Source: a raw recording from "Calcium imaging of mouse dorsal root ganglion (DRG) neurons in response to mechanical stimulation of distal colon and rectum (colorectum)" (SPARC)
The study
The authors image whole DRGs still connected to the colorectum ex vivo, to characterise how colorectal sensory neurons respond to mechanical and chemical stimuli and where they lie in thoracolumbar and lumbosacral ganglia.

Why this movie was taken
It is one of many recordings covering different mice, ganglia and stimuli, not chosen for what it shows, and may be uneventful. T13 ganglion, male mouse, 17.2 weeks, saline group (not explained further). The file name indicates mucosal shear (fluid flow along the colorectal lining); onset times are not recorded. VGLUT2 sensory neurons express GCaMP6f (brighter when calcium rises); only a small share serve the colon. Widefield. Top: fluorescence, reduced in size. Bottom: same field, aligned, each spot's rise over its baseline relative to its surroundings (black none, white 4%), lightly smoothed in space and time. It hides whole-field changes; focus shifts, movement or drifting debris can light it up, and rings or crescents are probably dust on the optics. 175 frames, one in 12 kept, about 35 s (timed from this mouse's other recordings); brief events can be missed. Scale unknown.

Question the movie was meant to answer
Do any neurons in this ganglion change calcium during colorectal mucosal shear, and if so, which and when?

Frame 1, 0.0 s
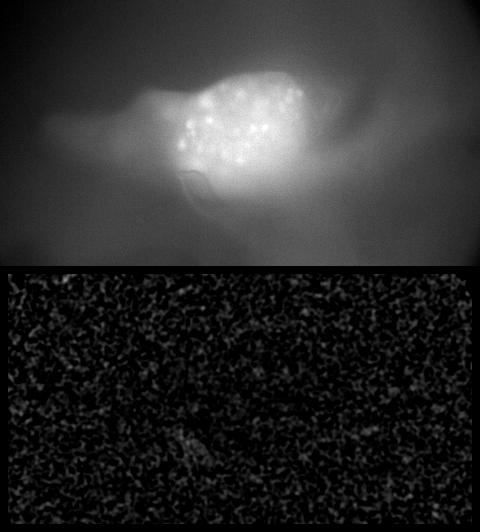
The T13 ganglion houses the cell bodies of sensory neurons whose axons split, one branch running to peripheral tissue and the other to the spinal cord. From other work, the few that serve the colorectum at this level reach it through the splanchnic nerves. Fluid shearing the mucosa should deform their endings and open mechanically gated channels; if the endings reach threshold, spikes travel toward the cord and can invade the soma, where voltage-gated calcium channels open and GCaMP6f brightens. A responder should therefore be an isolated, soma-sized spot with a fast rise and slower decay, among many silent neighbours serving other tissues.

At present the neurons appear to be at rest. Two dozen or so somata stand out against the haze of out-of-focus cells, mostly along the ganglion's margins, but their steady brightness probably reflects reporter level, depth and resting calcium rather than firing. The change map shows only noise-like speckle over the ganglion, with no soma-sized rise. A faint elongated patch follows the thin fold at the ganglion's lower edge, more likely a slight shift of loose sheath or connective tissue than neuronal calcium. Whether shear has begun is unknown, so this frame cannot be taken as a confirmed pre-stimulus baseline.

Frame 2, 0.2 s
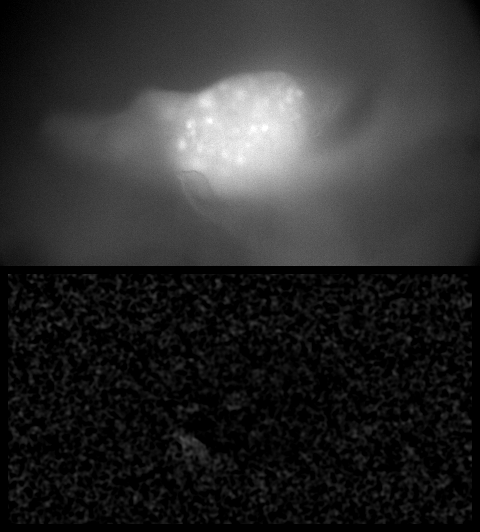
The ganglion's neurons remain quiet over this fifth of a second: the same marginal and central somata keep their brightness, and none shows a rise that clearly exceeds the noise. Two very faint marks now lie over the ganglion, one at the cluster of somata at its left margin and one near its middle. Each is an arc and not a filled cell body, and each lies on a ring that keeps its place in other recordings of this ganglion although the tissue sits elsewhere in the field. They are therefore almost certainly dust on the optics, made visible because the tissue is slightly off its usual position, and not calcium. GCaMP6f would need a few tens to hundreds of milliseconds to report a burst of spikes, so this interval could catch an abrupt onset but would say little about a slowly recruited one.

The patch along the fold persists at the ganglion's lower edge, in keeping with a small displacement of loose sheath tissue. Its elongated shape, following the fold rather than any soma, still argues against neuronal firing.

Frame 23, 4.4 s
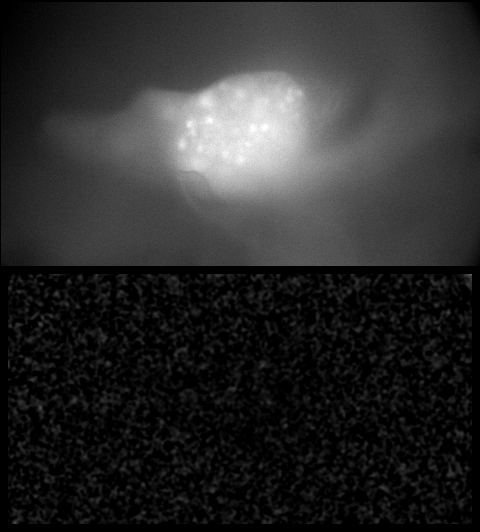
One small cell at the ganglion's upper margin may have fired briefly. A compact, filled spot about the size of a small soma appears there at 1.4 s, peaks at 1.6 s roughly 2-4% above its surroundings, and falls back over the next half second or so. A fast rise and slower fall in one place is what GCaMP6f gives after one spike or a short burst, and in DRG somata it can resolve single spikes (PMC6513768). No tissue shift accompanies it. With only a few samples, a particle drifting over the tissue cannot be excluded, so this is a weak candidate.

No other neuron responds. The sheath patch and the lower arcs of the two dust rings hold for more than three seconds, then fade together between 4.0 and 4.4 s as the ganglion moves by less than a soma's width toward its upper margin, and the upper arcs begin to show instead. Marks that switch sides when the tissue moves belong to the optics, so they are not candidate responders. The tug could come through the attached nerve from colorectal movement or fluid flow, or from the bath, so it cannot be used to time shear onset.

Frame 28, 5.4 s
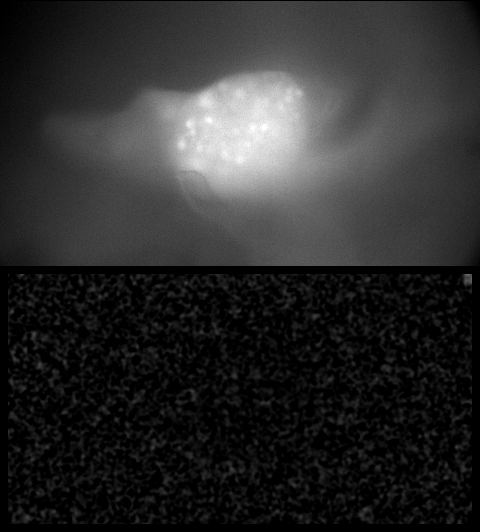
The ganglion's neurons stay quiet over this second. The somata along the margins and in the middle keep their brightness, and none produces a compact rise that stands clear of the noise. A faint mark near the middle of the ganglion at about 4.6-5.0 s is the upper arc of the dust ring there, and by 5.2 s the ring at the left margin shows too, encircling one of the bright cells by chance.

Calcium entering a firing soma should brighten most of the cell body, whereas these rims follow rings that stay fixed in the optics. They appear because the ganglion has just moved to a new position. The somata are about as sharp as at 4.4 s, so the move was mainly sideways, with little change in depth, and the in-focus cells are still being watched at the same plane. If shear is already under way, it has not visibly recruited any of them; weak firing or deeper cells could still be missed.

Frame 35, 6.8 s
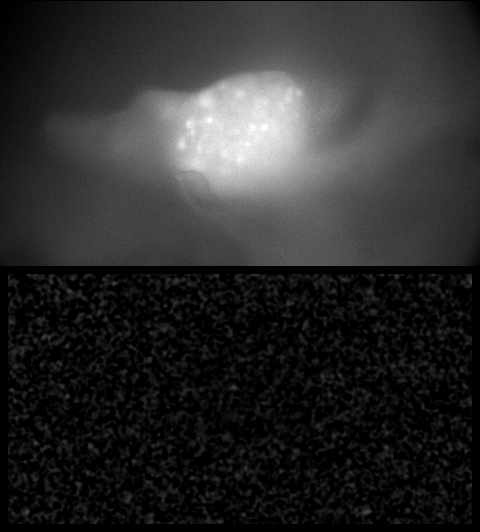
The ganglion's neurons remain at rest through these 1.4 s: no soma brightens, and the change map over the ganglion shows nothing beyond noise and the faint dust arcs.

The left-margin arc looks weaker in places but, averaged over a second, keeps its strength, and the somata are as sharp as at 5.4 s. The ganglion has therefore settled in its new position after the displacement, and there is no decaying calcium transient in the cell that the ring happens to encircle.

With the tissue steady, this silence is somewhat better evidence than before. A sustained train of spikes invading an in-focus soma should have kept GCaMP6f raised across several of these samples. It still cannot separate a stimulus that has not started from shear that fails to excite the few colon-serving neurons here, and single spikes or deep cells could go undetected.

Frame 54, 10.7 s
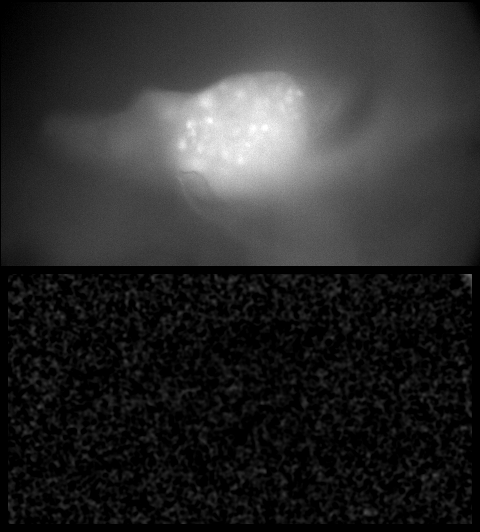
The ganglion's neurons stay quiet for another four seconds. The left-margin, central and upper-right somata keep their resting brightness, and none produces a compact rise that lasts from one sample to the next. The faint arc at the left-margin cluster stands out around 8.0 s and less so by 8.9 s, but on average it persists at about the same level. A steady arc on a fixed dust ring means only that the ganglion is holding its displaced position; it says nothing about the cell beneath. The ganglion has made no net movement, and the somata and sheath fold remain about as sharp as before.

This longer silence makes strong, sustained firing in the in-focus somata unlikely over this period. If fluid is already flowing, the few colon-serving neurons here may be insensitive to shear, firing too sparsely to raise somatic calcium detectably, or lying too deep. If it has not started, this is simply rest. The recording still cannot tell these apart.

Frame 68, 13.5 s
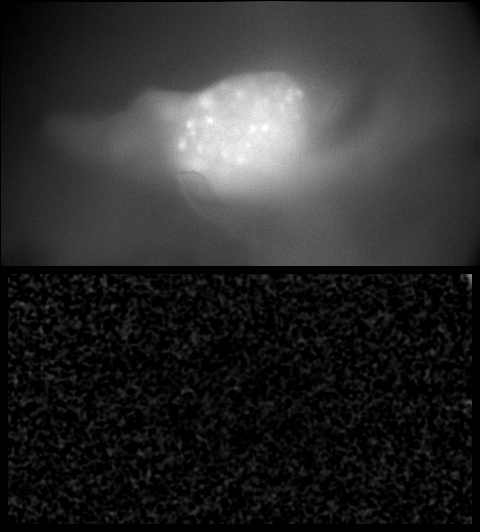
The ganglion's neurons show no calcium response over these 2.8 s. No soma-sized rise lasts from one sample to the next, and apart from the dust arcs the change map over the ganglion stays at the level of its noise. The somata at the left and upper-right margins are as sharp as at 10.7 s, so the tissue has held its depth, and the in-focus cells could have reported a sustained rise of about 1.5% or more.

The faint arc at the left-margin cluster is present throughout, including at 13.5 s. It traces a fixed ring and never fills a soma, so its presence is no hint of repeated firing in the bright cell it encircles. If shear is under way, it has still not detectably recruited any in-focus neuron.

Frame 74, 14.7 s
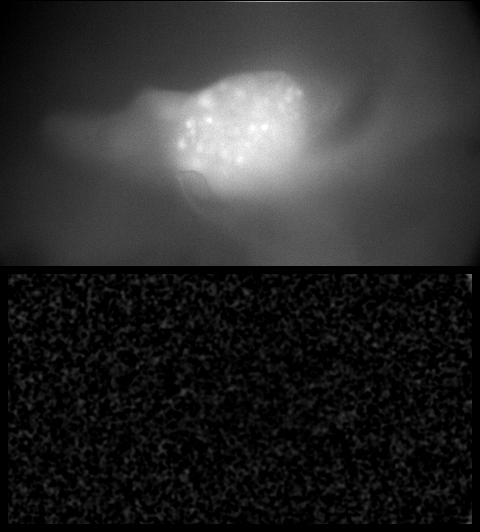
The ganglion's neurons remain at rest: the left-margin, central and upper-right somata hold their brightness through these 1.2 s, and no compact rise persists above the noise. The faint arc at the left-margin cluster sinks toward the surrounding speckle and is hard to pick out by 14.3 s, although its average strength hardly changes. It belongs to a dust ring, so neither its presence nor its fading reports calcium in the cell behind it. The ganglion has made no net movement.

No in-focus neuron shows the build-up of calcium expected if shear were driving repeated spikes into its soma. Either the stimulus has not begun, or any colon-serving cells here are silent, firing too sparsely to detect, or too deep; this interval does not favour one over another.

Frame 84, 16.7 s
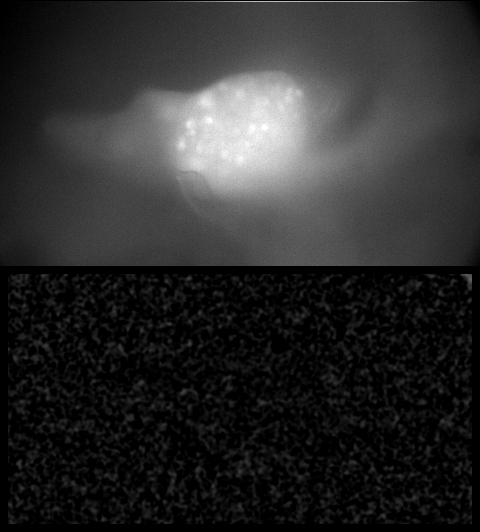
The ganglion's neurons remain at rest: over these two seconds the left-margin, central and upper-right somata keep their brightness, and none fills with a compact calcium rise. The faint dust arc at the left-margin cluster is more visible around 15.7 and 16.7 s than between, against a level that barely changes. The somata lose perhaps 1-2% of their contrast by 16.7 s, hardly more than the sampling noise, so at most the tissue has drifted minutely in depth; many cells losing contrast together would not be calcium falling in each of them.

A broad, very weak patch near the ganglion's lower left edge at about 16.1-16.3 s hardly exceeds the speckle, has no cell outline and is gone by 16.7 s, so it does not count as a response.

Nearly halfway through the recording, no in-focus neuron shows detectable sustained recruitment. With shear onset unknown, this still does not establish insensitivity to shear.

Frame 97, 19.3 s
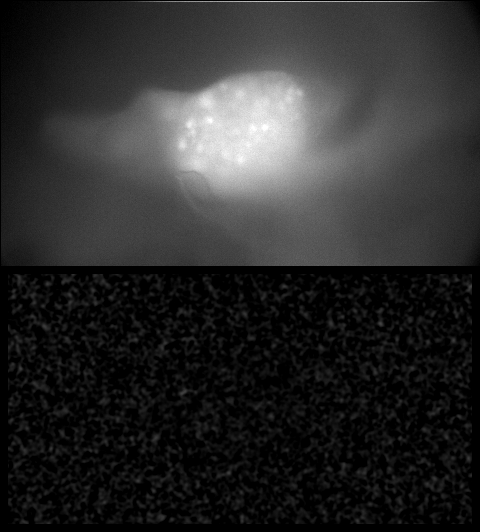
The ganglion's neurons remain at rest through these 2.6 s: the left-margin, central and upper-right somata keep their brightness, and no compact rise lasts from one sample to the next. The small streak beside a bright soma of the left-margin cluster at 19.3 s is the top of the dust ring there, now slightly weaker around 17 s and stronger again by 19 s. It is not a separate event and does not make that cell a candidate responder.

The somata have regained the percent or so of contrast they lost by 16.7 s, which would fit a minute drift in depth and back, if it is more than noise. The ganglion has not moved measurably to the side. Past the midpoint, there is still no detectable sustained recruitment by shear, if shear is under way.

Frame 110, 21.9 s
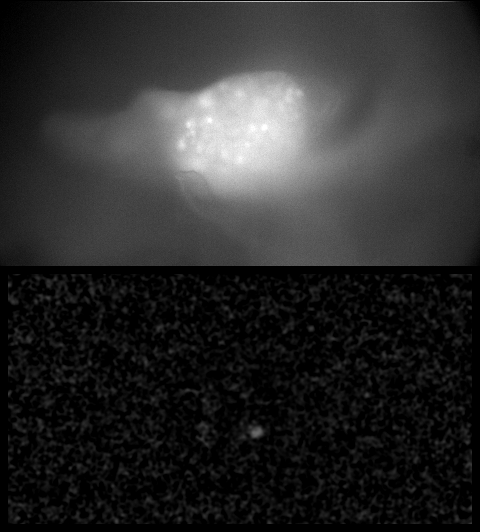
One neuron in the lower middle of the ganglion has probably begun to fire, making it the clearest candidate responder so far. A compact, filled spot the size of a slightly blurred soma emerges at 20.1-20.5 s and stays in place. Its calcium climbs to about 2% above baseline by 20.9 s, slips to about 1% at 21.3 s, and climbs again past 2% by 21.9 s. Two surges suggest two runs of spikes, each adding calcium faster than it is cleared. No distinct soma stands out there in the raw fluorescence, so the cell is probably dim at rest or slightly deep, and haze from its neighbours would dilute its apparent rise.

The tissue keeps its position and the other somata their sharpness during this rise, so movement or a focus change is an unlikely cause. A spot at the same place also brightened and faded in a distension recording at what appears to be the same focal plane, which makes settled debris less likely. The timing could fit shear recruiting a colon-serving afferent. But mucosal afferents are rare in the mouse splanchnic pathway (about 4% of its mechanosensitive fibres, PMC6288476), and spontaneous firing cannot be excluded without the stimulus onset.

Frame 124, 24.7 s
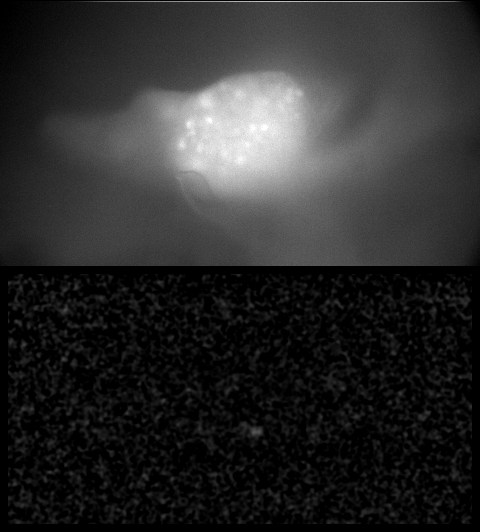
The candidate neuron in the lower middle of the ganglion passes its calcium peak and is now probably clearing calcium as its firing slows or stops. Its compact signal peaks at about 22.5 s, some 2.5% above baseline, falls to about 1.9% by 23.1-23.5 s, and by 24.7 s is roughly half its peak, still in the same place. Decline in place makes debris less likely. GCaMP6f separates single spikes at up to 4 Hz in DRG somata (PMC6513768), so a rise and fall spread over seconds points to repeated firing and not one spike; slow clearance from the soma could also prolong it.

The other somata keep their sharpness and the ganglion its position, so a focus change is unlikely to be producing the decline. A small mark above the candidate appears at 23.5 s and fades within half a second. It is compact in only one sample, which the alignment also shows slightly jogged, so it does not count as a second cell. Whether shear drove the candidate remains unknown.

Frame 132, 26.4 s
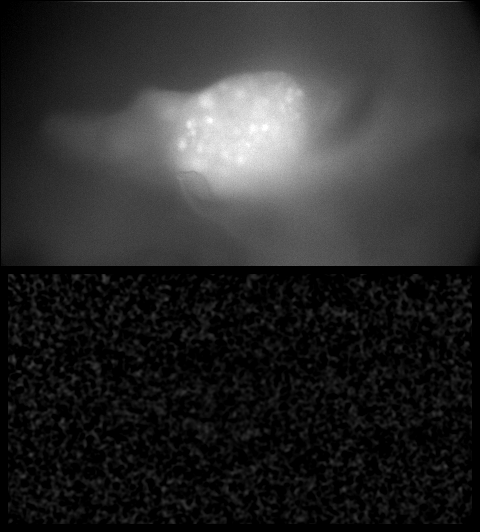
The candidate neuron in the lower middle of the ganglion has probably finished clearing its calcium. Its compact spot is still there at 24.9 s, only a faint patch from 25.3 to 25.7 s, and close to the noise by about 26 s. The whole event, from onset near 20.1-20.5 s, lasted about six seconds. After the peak at 22.5 s the signal took about two seconds to halve and a little over three to disappear, far slower than GCaMP6f falls after a single spike, so firing probably tapered off, or pumps and mitochondria cleared a sizeable calcium load slowly. The other somata stay as sharp as before, so focus drift is an unlikely cause of the loss.

The faint dust arc at the left-margin cluster is still present from 25.3 to 26.1 s, showing that the ganglion kept its position while the candidate's signal ended. No other neuron joined in. A single event would fit a brief or adapting response to shear, but spontaneous firing fits equally well.

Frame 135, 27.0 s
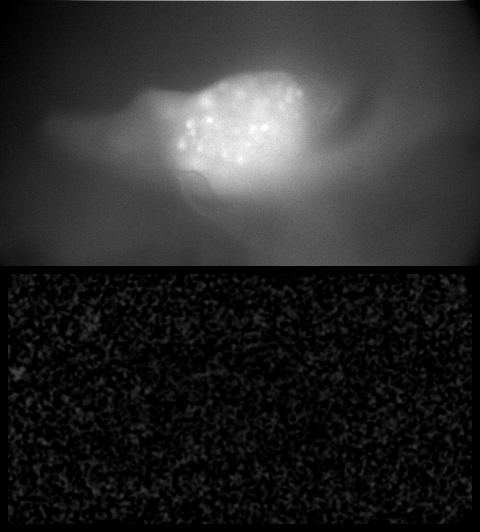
The ganglion begins to move again while its neurons rest. At about 26.6 s the field jumps slightly, and the arc that had lain at the left-margin cluster since the earlier displacement disappears. The candidate in the lower middle had already fallen to near baseline before this movement, so its decline cannot be blamed on it, and it stays at baseline here. The somata are about as sharp as at 26.4 s.

Outside the ganglion, beyond the visible end of the nerve-like tissue on its left, a small irregular patch brightens at 26.8 s and is already weaker at 27.0 s. No soma is seen there, so a drifting particle or noise in the dim background is more likely than neuronal firing. A very faint, diffuse patch near the ganglion's lower left edge at 26.4-26.6 s is gone by 26.8 s and does not count as a cell. No second neuron is recruited, and the candidate shows no repeat firing that could tie it to ongoing shear.

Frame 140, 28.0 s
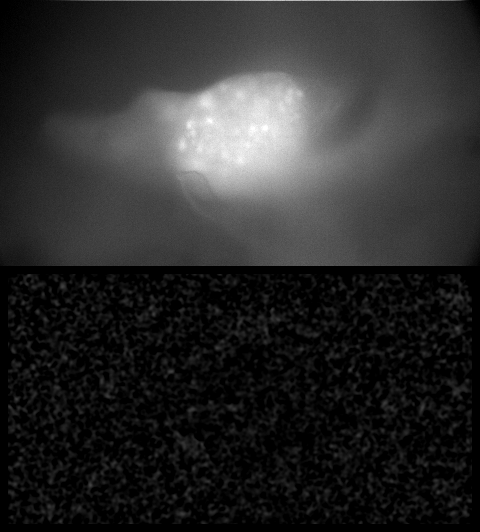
The ganglion's neurons remain essentially at rest while the ganglion itself shifts slightly away from its upper margin. From 27.6 s the upper edge darkens along its length, and at 28.0 s a weak, irregular patch lies over the sheath fold at the lower edge, with faint lower arcs of the two dust rings. Movement of the whole ganglion with its loose sheath explains these together; calcium entry does not. At 27.4 s a rounded area several somata wide near the upper margin dims in one sample only. Calcium in many cells would not fall and recover together so fast, so a shadow from something drifting past is more likely.

A very faint mark in the candidate neuron's part of the ganglion may be present from about 27.4 to 28.0 s, but it hardly exceeds the speckle. Only growth into a filled, soma-sized spot would suggest renewed firing. The patch outside the ganglion had gone by 27.2 s, as expected for noise or a drifting particle. No second neuron is detectably recruited.

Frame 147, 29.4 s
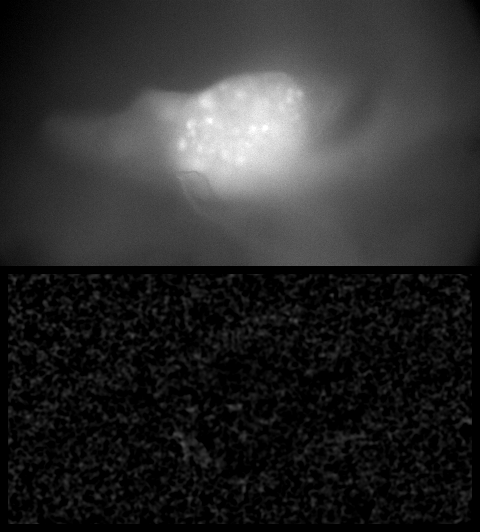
The ganglion has shifted back close to the position it held in the first four seconds, and its neurons show no convincing calcium response. The patch along the sheath fold strengthens from 28.2 s and persists, and the lower arcs of the two dust rings, at the left-margin cluster and near the middle, stay with it. The same trio was present before the displacement at 4.0-4.4 s, when the lower arcs also showed and the upper ones did not. A sheath fold has no neurons to fire and the rings lie in the optics, so one movement of the tissue accounts for all three.

The left-margin mark looks compact around 29.0 s, but it lies on the ring and keeps about the same strength to 29.4 s, so it is no evidence of a calcium rise in the cell there. The candidate in the lower middle shows no renewed firing. Its one event remains the most credible response, and its link to shear is still unknown.

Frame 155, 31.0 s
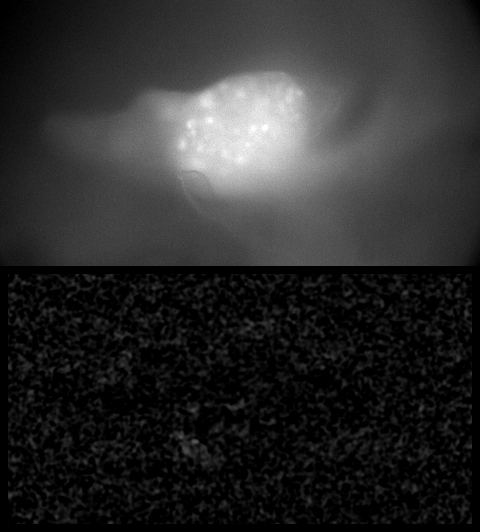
The ganglion stays displaced, and no neuron shows a convincing new calcium response. The patch along the sheath fold persists throughout these 1.6 s, and the lower arcs of the two dust rings stay with it at a steady strength; their apparent brightening around 30.0-30.2 s is within the sampling noise.

Two cells driven by the same shear could rise together, but these marks are narrow curves on rings fixed in the optics, whereas calcium entering through the soma membrane during repeated spiking should brighten a rounded cell body. They report the ganglion's position and nothing about the cells behind them. The lower-middle candidate stays at or slightly below baseline. With the tissue moved by only a small fraction of a soma's width, a repeat as strong as its first event should have been seen, so its single event remains the clearest response, with no established link to shear.

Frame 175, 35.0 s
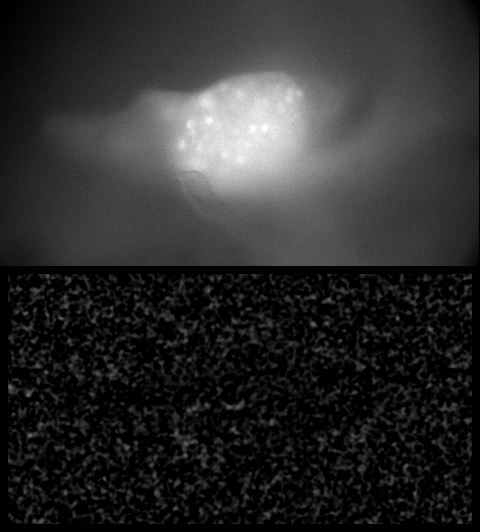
The ganglion stays displaced to the end of the recording, with no convincing new calcium response, but the whole preparation dims abruptly at 31.2 s. Fluorescence falls by about 1.7% over the ganglion and about 3% in the nerve-like tissue and in the surroundings, bottoms at 31.6 s, and recovers over about a second to slightly below its earlier level. A drop that is at least as large where there are no somata is not neurons losing calcium together; a change in illumination, bath level or out-of-focus tissue is more likely. The ganglion also shifts a little at this time. The patch of relative brightening along the nerve's upper edge, with darkening beside it, comes and goes with this dimming and is not axonal calcium. Fluid flow could disturb the bath this way, but that is a guess and does not date the shear.

The sheath-fold patch and dust arcs last together to at least 34.4 s; the weaker fold at 35.0 s, amid stronger speckle, says little. The lower-middle candidate does not fire again detectably. One neuron therefore probably responded, from about 20 to 26 s, and a small cell at the upper margin may have fired briefly at 1.6 s. Either could be evoked or spontaneous. The silence of the other in-focus somata is unsurprising, since few T13 neurons serve the colorectum; sparse firing or deep responders could have been missed.

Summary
T13 sensory neurons send one axon branch to peripheral tissue and another to the spinal cord. Shear should deform the endings of the few that serve the colorectum. If this triggers spikes that invade the soma, calcium enters through voltage-gated channels and GCaMP6f brightens.

For the first 20 s the in-focus neurons showed no sustained calcium rise. One small cell at the upper margin may have fired briefly, with a filled spot that rose at 1.4 s, peaked at 1.6 s and faded over about half a second. One probable neuron in the lower middle then raised its calcium from about 20.1-20.5 s in two surges, peaked at 22.5 s some 2.5% above baseline, took about two seconds to halve and was near baseline by 26 s. This probably reflects repeated spikes followed by calcium clearance, and it did not detectably repeat. The arcs at the left-margin cluster and in the middle are dust on the optics that shows when the tissue is displaced: they switch sides as the ganglion moves at about 4.4 s and again around 27 s, when the sheath-fold signal also returns. At 31.2-31.6 s the whole field dims by about 2-3% and largely recovers, cell-free surroundings included, so this is not a neuronal response.

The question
The movie answers this partly. One neuron in the lower middle probably changed calcium, from about 20 to 26 s, as a compact, filled spot that stayed in place while the tissue was still and other somata kept their sharpness. No distinct resting soma marks it, but a spot at the same place brightened and faded in a distension recording at what appears to be the same focal plane, which supports a cell. A small cell at the upper margin is a weaker candidate, at 1.6 s; with so few samples a drifting particle is possible. No other soma responded convincingly. Without the shear onset, neither event can be called evoked or spontaneous. Sparse firing, deep cells and brief events between sampled frames could have been missed.

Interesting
1. The candidate's calcium rose over about two seconds and took over three to fall, whereas GCaMP6f separates single spikes at up to 4 Hz in DRG somata (PMC6513768). Firing may have built up and tapered off, or the soma may have cleared a large load slowly. Confidence is moderate, because only one frame in 12 was examined. Full-rate imaging with axonal recording, compared with counted electrical stimuli, would separate these.

2. The same site was active in both a shear and a distension recording. In mouse, afferents answering both mucosal deformation and stretch are reported in the pelvic but not the splanchnic pathway, and pure mucosal afferents are rare in the splanchnic (PMC6288476). This cell may therefore be firing spontaneously, or be a stretch-sensitive afferent excited because flow also distends or tugs the gut. Confidence is low, with one cell and no stimulus times. Repeated timed shear with pressure records, and retrograde labelling from the colorectum, would test it.

3. The ganglion moved at about 4.4 s and returned close to its earlier position after 27 s. Colorectal movement or flow could tug it through the nerve. Displacement is well supported; its cause is a guess. Synchronised colorectal video and flow records, with the nerve slackened or pinned, would test this.

